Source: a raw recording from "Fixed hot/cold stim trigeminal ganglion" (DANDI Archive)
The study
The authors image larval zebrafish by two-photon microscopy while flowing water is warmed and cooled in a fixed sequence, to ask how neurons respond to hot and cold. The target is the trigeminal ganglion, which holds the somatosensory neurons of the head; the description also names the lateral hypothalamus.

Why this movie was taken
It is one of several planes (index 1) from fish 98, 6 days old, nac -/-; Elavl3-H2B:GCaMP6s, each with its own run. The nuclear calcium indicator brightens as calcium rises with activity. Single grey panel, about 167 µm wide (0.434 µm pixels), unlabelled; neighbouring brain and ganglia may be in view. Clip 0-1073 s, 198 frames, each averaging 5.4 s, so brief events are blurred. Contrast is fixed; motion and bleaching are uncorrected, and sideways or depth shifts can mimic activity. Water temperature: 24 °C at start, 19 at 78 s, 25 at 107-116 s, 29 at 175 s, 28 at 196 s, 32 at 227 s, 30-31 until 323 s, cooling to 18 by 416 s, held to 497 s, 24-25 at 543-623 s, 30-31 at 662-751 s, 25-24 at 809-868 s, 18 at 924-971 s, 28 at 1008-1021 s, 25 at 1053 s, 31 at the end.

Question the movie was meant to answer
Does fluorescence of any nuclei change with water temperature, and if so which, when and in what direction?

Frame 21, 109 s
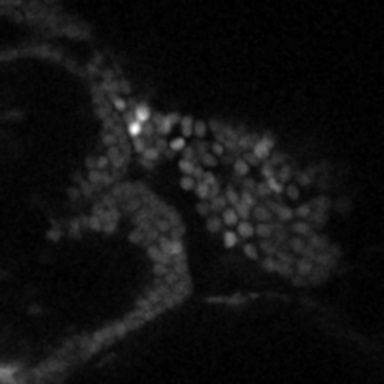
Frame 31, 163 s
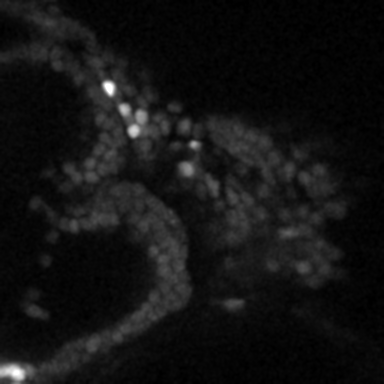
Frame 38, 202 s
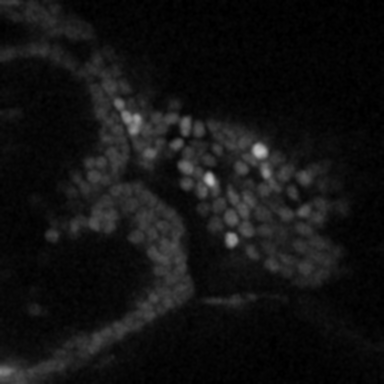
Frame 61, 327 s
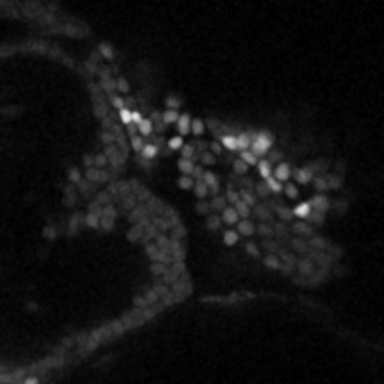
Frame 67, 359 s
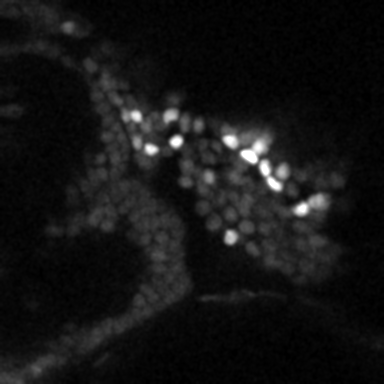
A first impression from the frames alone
Cleft neurons light up in sequence as the water warms, as if dividing the warm range among neighbours. Seen: one or two cleft cells lead on rewarming from cold (109-120, 528-550, 1002-1008 s). A different immediate neighbour is intense at 664-670 s near 30 °C and bright again at 1040 s after warming to 28 °C. Two further cells stay bright in lasting warmth (272-332, 703-768 s). On the third warming the first cell hands over to the neighbour between 1008 and 1040 s. Inference: a small patch may contain warm cells with staggered thresholds or adaptation speeds, rather than one warm type. Against: the neighbour was not clearly intense in the first heating, and depth shifts at each warming could bring cells in one after another.

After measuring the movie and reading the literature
Neighbouring cells split mild warmth from heat
In one young zebrafish, two neighbouring nerve cells beside the brain were bright at mild warmth and dimmer in lasting heat while two others were bright mainly in heat, but the proposed orderly relay through a middle cell did not repeat.

What fails comes first. The proposed relay through neighbour B occurs in one of three warmings. B is burst-like and, in the third run, peaks at 1045 s while the water is cooling. In two other larvae, none shows the mild-warm and hot pair in the cleft. Thresholds cannot be separated from adaptation with this fixed sequence, and no marker shows that the cells are trigeminal.

What remains is a split among four nuclei of one fish. A and E wake at mild warmth and are dimmer in lasting heat (from .80 to .25 and from .54 to .05 above baseline). C does the reverse (.09 to .51). D is mixed: it shows early bumps, perhaps light from E, then stays bright in heat and outlasts C as the water cools. A precedes C in three of three warmings at three different criteria. The evidence is thinner than this sounds: C's third response is brief and falls in a depth excursion, and E led in only two of three.

Depth is the serious rival, since tissue texture moves with temperature and accounts for about half the variance of A and C. Matching on three texture components left 4 of 20 mild-warm frames, all paired with one hot frame; at a looser tolerance 12 pairs, with five hot frames. A was brighter at 25 °C in 4/4 and 11/12, E in 4/4 and 12/12, and C brighter in heat in 4/4 and 12/12. Depth alone is unlikely, not excluded. Averaging over 5.4 s and clipping blur onsets and flatten peaks of A and B, but cannot reverse a preference.

Two of five other movies, planes 3 and 0 of this fish, hold both kinds, though plane 0's mild-warm signal is dim. They may be the same nuclei. In plane 3 the hot cell flickers first in warming 1 (103 s against 108 s); only its lasting response, at 185 s, is later.

A plain ladder of thresholds does not fit A. Cooling through 29-25 °C just after heat, it stayed at .15-.22, while depth-matched frames of the slow second cooling read .34-.66, in 6 of 6 comparisons from one pair of coolings. It depends on history.

The inference is ordinary diversity of thermosensory neurons, with adaptation or heat suppression; that cause is untested. The nearest paper I opened, on mouse C-fibres (PMC7272120), already reports low- and high-threshold heat fibres and firing suppressed by warmth. What is left is their adjacency, at fish temperatures, in one larva. The record reports no responses and ten searches found no source paper, so absence from print is not established. Steps from several baselines with volume imaging and a marker would decide.

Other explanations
1) Depth shift as the whole cause, about 10%. For: three texture components account linearly for 53% of A, 52% of C, 47% of E, 33% of B, 17% of D; strict 3-component matching leaves few independent frames. Against: opposite preferences persist at every tolerance, and B was 1.0 at 675 s but .21 at a near texture at 1007 s while A did the reverse, .27 and 1.0 (two-way, a check, with three components).
2) Adaptation or rate instead of thresholds: A holds activity at steady 24-25 °C (571-620 s), against pure rate; its silence after heat favours history. Not separable here.
3) Spontaneous or movement-related bursts for B, about 50% for that cell; behaviour was not recorded.
4) Spill between touching nuclei: probably D's early bumps beside bright E; also possible for z0 and z3 hot cells, which show early bumps. It cannot make A and C opposite.
5) Direct effect of temperature on GCaMP: opposite signs in neighbours exclude it as main cause.
6) Not trigeminal (central or another cranial ganglion): untestable.
7) Processing: frames are 5.4 s averages with gamma, clipping and smoothing. Averaging can hide onset differences of a few seconds and clipping flattens A and B, but the A-C gaps are 22-142 s at 35% (11 s at the least, at 25% in warming 3), and clipping cannot reverse preference. Single-plane sampling could produce apparent appearance, hence rival 1.

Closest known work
Nearest opened: PMC7272120 (passages read), mouse forepaw C-fibres: one population excited by warm, with low- and high-threshold heat fibres, another cool-driven and suppressed by warming. Same: different thresholds and suppression among sensory neurons. Differs: mouse, fibres, no neighbour map.
PMC12222022 (passages read): mouse trigeminal neurons imaged in vivo; classes graded over 37-50 °C, others preferring noxious heat. Same: heat range divided by class. Differs: mouse, much hotter, no mild-warm cells fading in heat in the passages read.
PMC11991700 (passages read): cultured mouse DRG; TRPV1 level sets onset and speed of warm responses.
PMC9946826 (passages read): mouse insular cortex, intermingled transient and sustained thermal cells.
Left as new: only the adjacency of these kinds at 22-31 °C in one larval zebrafish, with A's dependence on history.
Not opened, leads from memory: Haesemeyer 2018 on larval zebrafish heat circuits (the id I tried was unavailable) and Yarmolinsky 2016, mouse trigeminal. These could contain it.

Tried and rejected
Depth from correlation with planes 0 and 3: rejected, both correlations rose and fell together. The earlier 16 matched pairs used two components and only 11 distinct hot frames; retained as weaker evidence (A 14, E 16, C 16 of 16 in the expected direction; D brighter in heat in 11, B in 15). Automatic counts: guide only, as many 'mild-warm' hits in z3 and fish 59 lie in drifting tissue. Residual correlations after regressing depth: A-E .45, C-D .66, A-C -.28 agree with two groups, but D-E .39 goes against a clean split. z3 and z0 first-onset times depend on criterion. No identity of cells across planes is claimed.

